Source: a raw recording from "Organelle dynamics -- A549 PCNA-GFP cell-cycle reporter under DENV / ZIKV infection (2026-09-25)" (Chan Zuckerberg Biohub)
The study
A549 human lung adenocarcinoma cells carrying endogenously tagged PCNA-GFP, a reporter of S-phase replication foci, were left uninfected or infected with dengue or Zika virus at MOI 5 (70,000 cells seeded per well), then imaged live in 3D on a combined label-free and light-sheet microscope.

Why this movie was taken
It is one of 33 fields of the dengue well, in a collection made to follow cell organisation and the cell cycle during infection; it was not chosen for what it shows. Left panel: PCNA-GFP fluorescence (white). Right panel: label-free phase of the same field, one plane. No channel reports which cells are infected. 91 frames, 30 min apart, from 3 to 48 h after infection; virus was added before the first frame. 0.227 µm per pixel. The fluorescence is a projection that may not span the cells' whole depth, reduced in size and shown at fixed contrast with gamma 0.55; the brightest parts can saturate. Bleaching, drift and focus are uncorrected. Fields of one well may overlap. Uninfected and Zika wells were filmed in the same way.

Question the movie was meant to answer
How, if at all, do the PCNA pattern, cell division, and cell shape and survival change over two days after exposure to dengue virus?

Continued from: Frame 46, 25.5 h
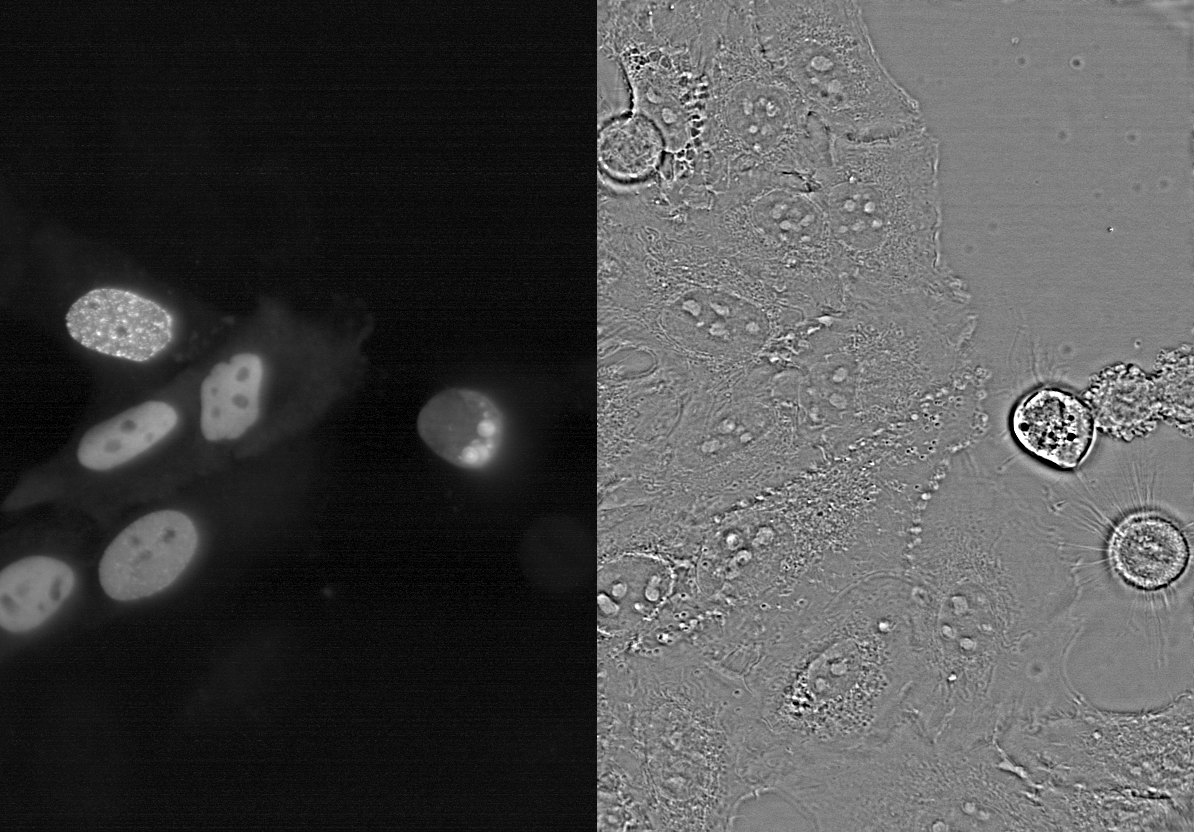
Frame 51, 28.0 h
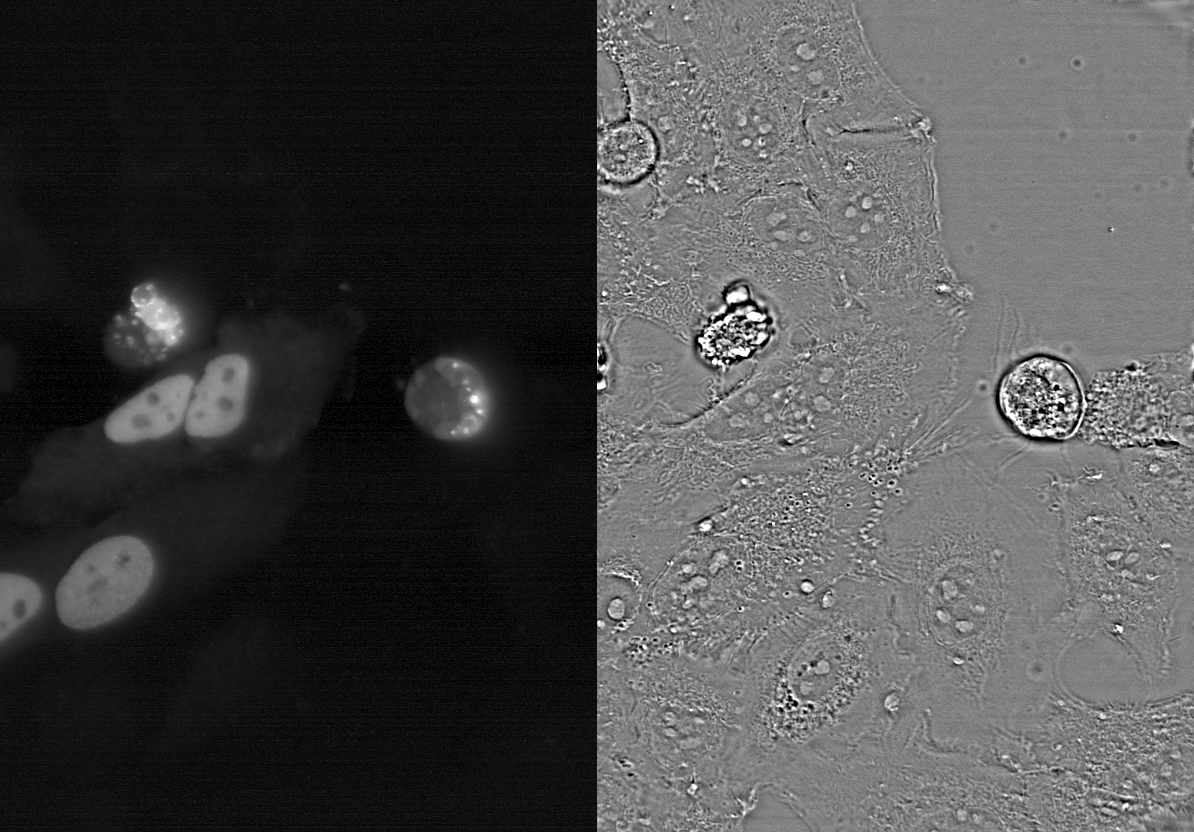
A second PCNA-bright cell dies, just after its replication foci disappear. The upper nucleus still has foci at 26.0 h, but by 26.5 h PCNA is smooth around intact nucleoli. By 27.0 h the cell is contracted and blebbing, with a shrunken, mottled nucleus. The nucleus collapses into a compact mass by 27.5 h and breaks into globules and a ring-shaped bleb by 28.0 h, consistent with apoptosis. The foci may have cleared because S phase ended after about 12.5 h, or because failing forks released their clamps. A clear sparse late-S stage was lacking, but the daughter that left S phase at 20.0 h also lacked one and survived, so this does not by itself point to fork failure. Infection status is unknown.

Division continues alongside death. The cell rounded on retraction fibres cleaves and re-spreads by 26.0 h, confirming mitosis. Another, at the lower margin, rounds at 26.5 h with its chromosomes lined up as a plate and has flattened by 27.0 h, so it also passes through mitosis.

The vacuoles beside the persistent round cell mostly disappear by 28.0 h, favouring reversible stress. The remaining PCNA-bright interphase nuclei show no new S-phase pattern, and the first dead cell still retains PCNA-GFP.

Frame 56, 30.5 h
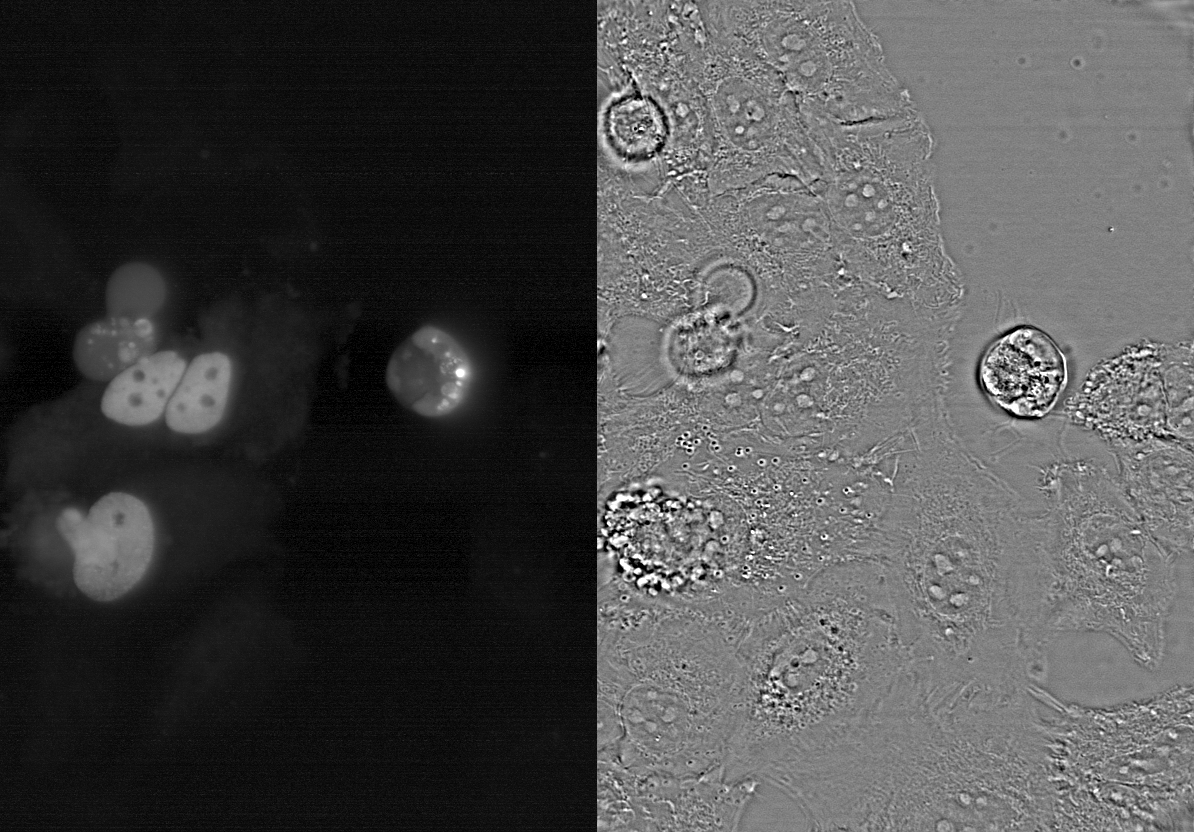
A third PCNA-bright cell probably starts to die. It is the cell at the left margin, born at 10.5 h as sister of the first to die, and the visible part of its nucleus never showed foci, so both sisters went about 11 and 19.5 h without entering S phase. Between 30.0 and 30.5 h it contracts into a granular, heavily blebbing body lying over its neighbour. A small lobe and haze of PCNA overlap the neighbour's nucleus, probably the dying cell's nucleus and released PCNA. The neighbour itself still has a distinct nucleolus and spread cytoplasm, though deformation or blebbing of its own nucleus is possible.

The second dead cell moves from fragmentation into swelling. Its bright globules dim after 28.5 h, and by 29.0 h one bleb has ballooned and keeps enlarging. Diffuse PCNA fills this blister while nuclear fragments stay in the body, suggesting that cytosol flows in beneath a detached membrane. Falling phase contrast fits water entry and early secondary necrosis, but retained PCNA argues against complete rupture.

The first dead cell remains compact. The paired PCNA-bright nuclei show no foci or mitosis. Deaths now cluster in time, but their link to dengue is still unproven.

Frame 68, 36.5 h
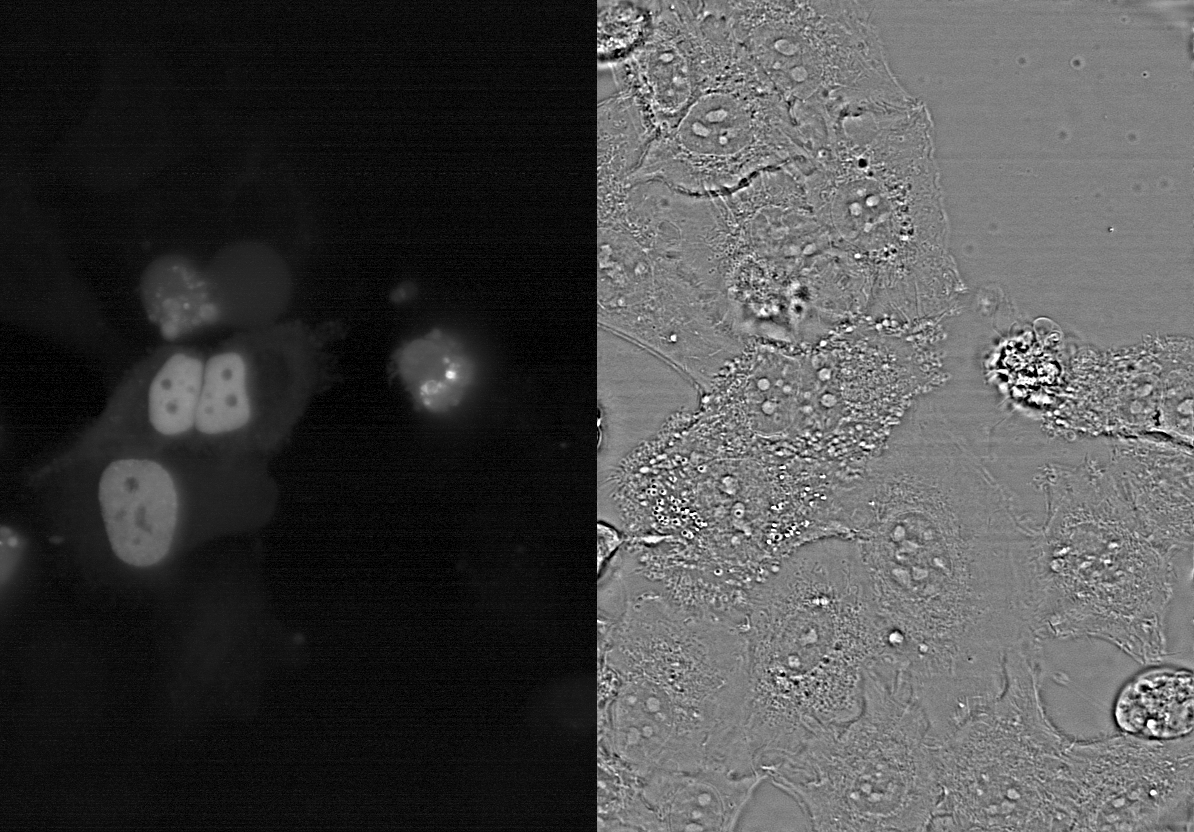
The third death runs to completion, and the neighbour it covered survives. By 31.5 h that neighbour's nucleus is a smooth oval with clear nucleoli, so the extra lobe belonged to the dying cell, which breaks into PCNA-containing globules at the left margin. The first dead cell, smooth until 32.5 h, blisters and turns ragged by 33.5 h, probably early secondary necrosis. The second's blister keeps swelling while its PCNA dims, consistent with dilution, leakage or both. At the lower right edge, a cell already rounded and covered in blebs at 32.5 h never re-spreads through 36.5 h, so death is likelier than normal mitosis.

Mitosis nevertheless continues. A PCNA-poor cell at the lower margin loses its nucleoli by 33.0 h, contracts on retraction fibres at 33.5 h, and by 34.0–34.5 h two flattened bodies with nucleoli lie there, separated by a dark boundary.

The three surviving bright nuclei show no S-phase pattern or mitosis. The pair, born at 13.0 h, has gone 23.5 h without foci, and the largest, which left S phase at 20.0 h, 16.5 h without dividing, so their cycles may be slowed or paused. Small PCNA-poor vacuoles beside the pair at 32–33 h soon vanish, but by about 35.5 h a larger round PCNA-poor zone lies against one paired nucleus. These cells become more granular and withdraw from a widening gap, suggesting stress, though dengue's role is unproven.

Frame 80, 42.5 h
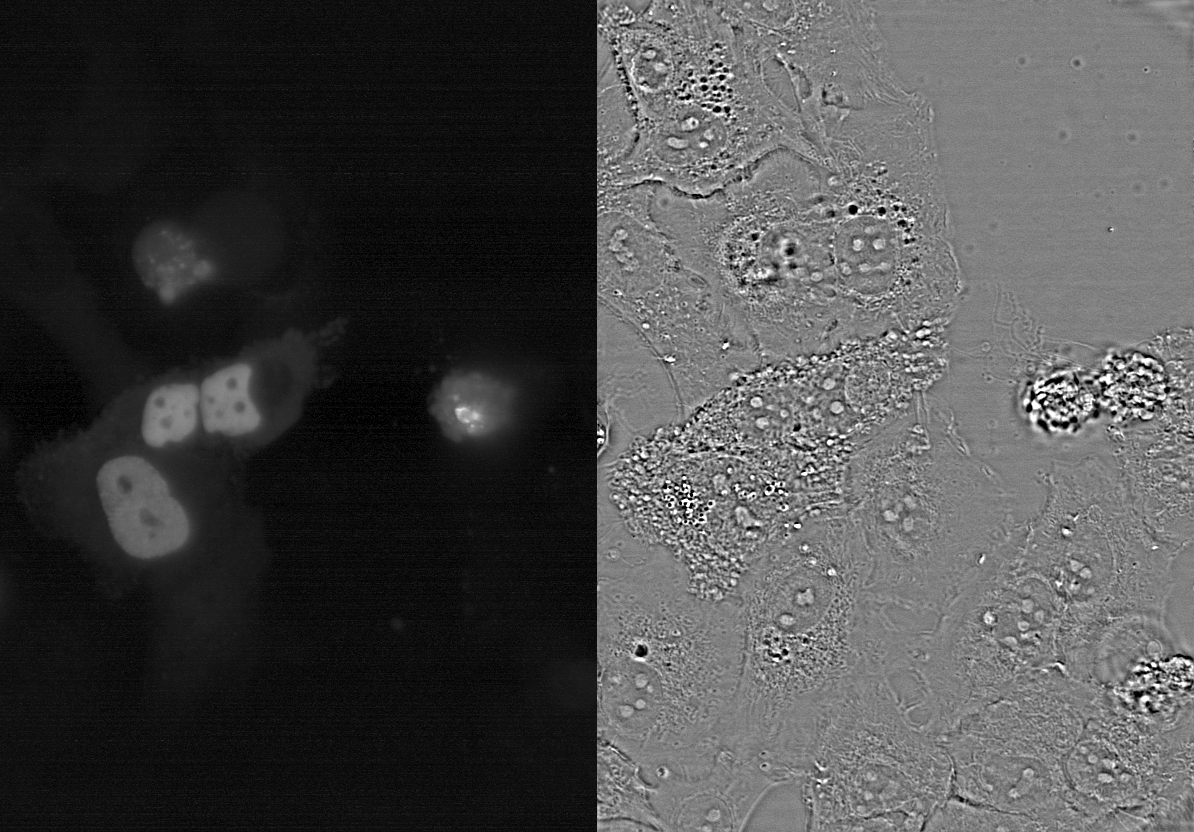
The surviving PCNA-bright cells persist without advancing visibly through the cycle, while death reaches a PCNA-poor cell. The pair has now gone 29.5 h since birth without foci, and the largest nucleus 22.5 h since S phase without mitosis, so a prolonged G1-like pause in the pair and a G2-like pause in the third are increasingly likely. From about 38.5 h one paired nucleus is progressively indented by the round, PCNA-poor cytoplasmic zone, and the pair begins to pull apart. The zone is finely granular in phase and sharply bounded, which favours a packed mass of organelles or membranes over a fluid vacuole. Dengue remodels perinuclear ER in other work, but nothing here identifies this zone as viral.

Beside the first corpse, a PCNA-poor cell collapses after 41.5 h into a granular body, probably dying. The rounded cell at the lower right edge turns ragged and granular, confirming death over mitosis. The second dead cell's blister nearly loses its PCNA, consistent with leakage.

Division has not stopped everywhere. A PCNA-poor cell at the gap loses its nucleoli at 37.5 h, is cleaving on retraction fibres at 38.0 h, and leaves two re-spread daughters with nucleoli by 39.0 h. Vacuoles accumulate around several other nuclei; similar clusters form late in uninfected cells, so they do not point to infection.

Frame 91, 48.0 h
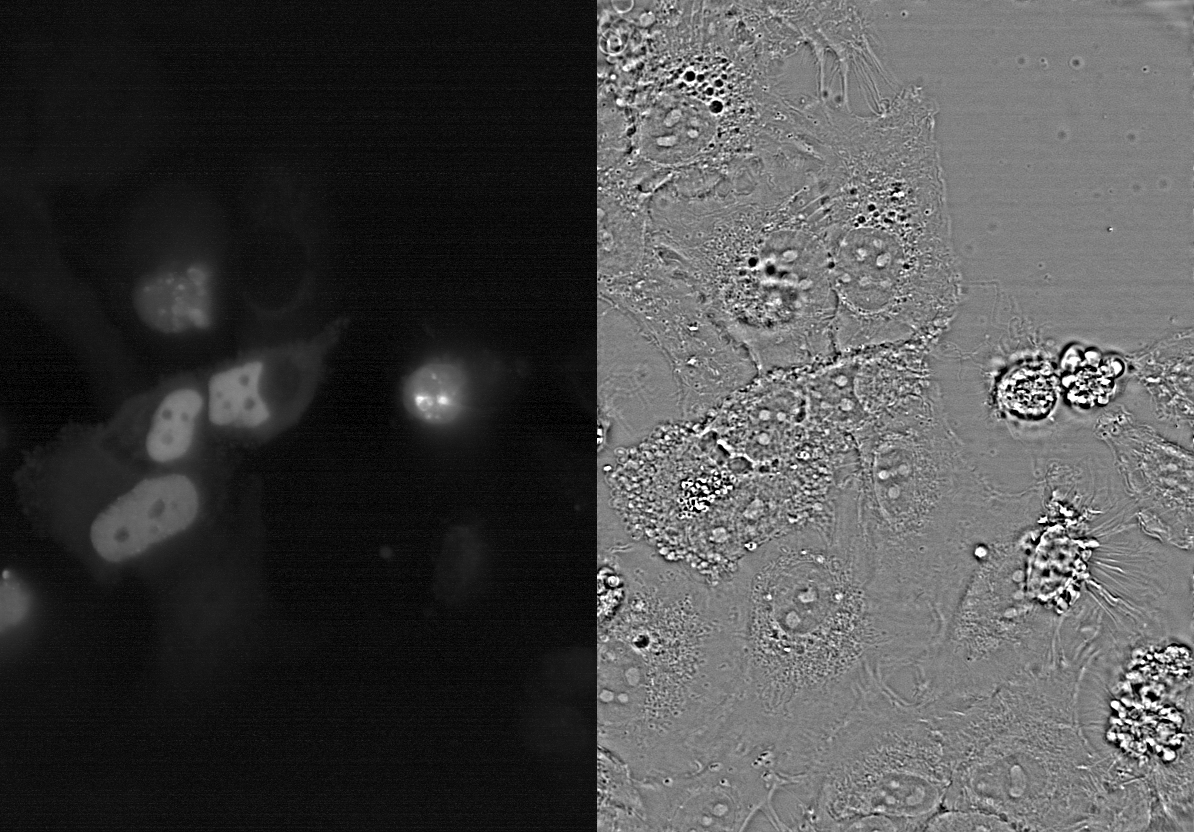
The three surviving PCNA-bright cells end the movie still in interphase. The pair has gone 35 h since its birth without entering S phase, and the largest nucleus 28 h since S phase without mitosis, supporting prolonged G1- and G2-like pauses, though not permanent arrest. They are not inert: the largest nucleus turns and elongates, and one paired nucleus narrows. The other stays cupped around the round, granular, PCNA-poor body, about 10 µm across, which is therefore stable; its viral origin is unproven.

Two more PCNA-poor cells collapse at the end. At the lower right edge, a cell still spread with clear nucleoli at 47.0 h is a blebbing, granular body on retraction fibres by 47.5 h, beside the older corpse. By 48.0 h a cell beside the gap, whose nucleus was intact 30 min before, has contracted onto retraction fibres. Its ragged, granular body suggests death, but mitosis cannot be excluded in one frame. Beside the first corpse, the collapsed neighbour breaks into rounded blebs, supporting apoptosis.

Overall, early replication and division give way to more death and fewer visible cycle transitions. No marker shows which cells are infected, so dengue cannot be assigned as the cause in any one cell.

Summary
These A549 cells load PCNA onto replicating DNA as foci, release it when forks finish, and disperse it through the cell when the nuclear envelope breaks down at mitosis. Early on the cycle ran freely and unsynchronised. One cell left S phase by 4.5 h, and PCNA-bright cells divided by 5.5, 10.5 and 13.0 h, their daughters re-spreading and re-importing PCNA within about an hour. One daughter entered S at 11.0 h, after about 5.5 h in G1, and largely finished by 20.0 h. An upper cell entered S at 14.0 h and lost its foci by 26.5 h. No tracked PCNA-bright cell entered S phase after that, and none divided after 13.0 h.

From 21.5 h, death joined division. Three PCNA-bright cells collapsed, beginning near 21.5, 27.0 and 30.0 h, with blebbing and PCNA-containing fragments consistent with apoptosis; the first and third were sisters born at 10.5 h that never showed foci. Some corpses later swelled, and PCNA-poor cells collapsed near 42 and 47.5 h. PCNA-poor cells still divided around 24–27, 34 and 38 h. The three PCNA-bright survivors neither replicated nor divided after 20.0 h.

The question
Partly answered. Ordered S-phase patterns and completed divisions at 3.0–20.0 h show that virus exposure did not immediately block the cycle. Later, transitions became rare and corpses accumulated. In three uninfected fields, PCNA-bright cells were still replicating or dividing after 36 h, and at 48 h each field held at most one granular corpse; this field and two other dengue fields each held about five or more. The contrast fits a dengue effect on survival and cycling, but it rests on one well per condition, and no cell has a known infection status. Perinuclear vacuoles also form late in uninfected cells, so they are not evidence of infection.

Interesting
1. The survivors are paused at two cycle stages. Tracking shows the pair are sisters born at 13.0 h, without foci for 35 h, and the largest nucleus left S phase at 20.0 h, without mitosis for 28 h. The long G1 is weaker evidence: one uninfected cell waited about 28 h in G1 before replicating. The G2-like pause stands out, since uninfected cells that could be timed divided about 1.5–4 h after their foci cleared, and two nuclei in another dengue field also stayed undivided, from about 24 to 48 h. DNA content, cyclin B1 and p21 staining, scored with an infection marker, would test this.

2. The upper cell collapsed within about 30 min of its foci clearing, after about 12.5 h in S phase. That length is not itself abnormal, as two sister nuclei in an uninfected field took about 14–15 h and then divided. Both S phases that ended after 14 h here cleared without the sparse, bright late-S clusters seen earlier and in uninfected cells. Incomplete late replication is possible, but two cells are weak evidence. EdU pulses, γH2AX and cleaved-caspase staining across all wells would test it.

3. One survivor's nucleus becomes cupped around a round, granular, PCNA-poor cytoplasmic body, about 10 µm across, present from about 35.5 to 48.0 h. It could be a mass of organelles, an engulfed corpse or remodelled ER. Its persistence is clear, its identity unknown. Staining for dsRNA, NS3, ER, Golgi and LAMP1, or correlative electron microscopy, would distinguish these.

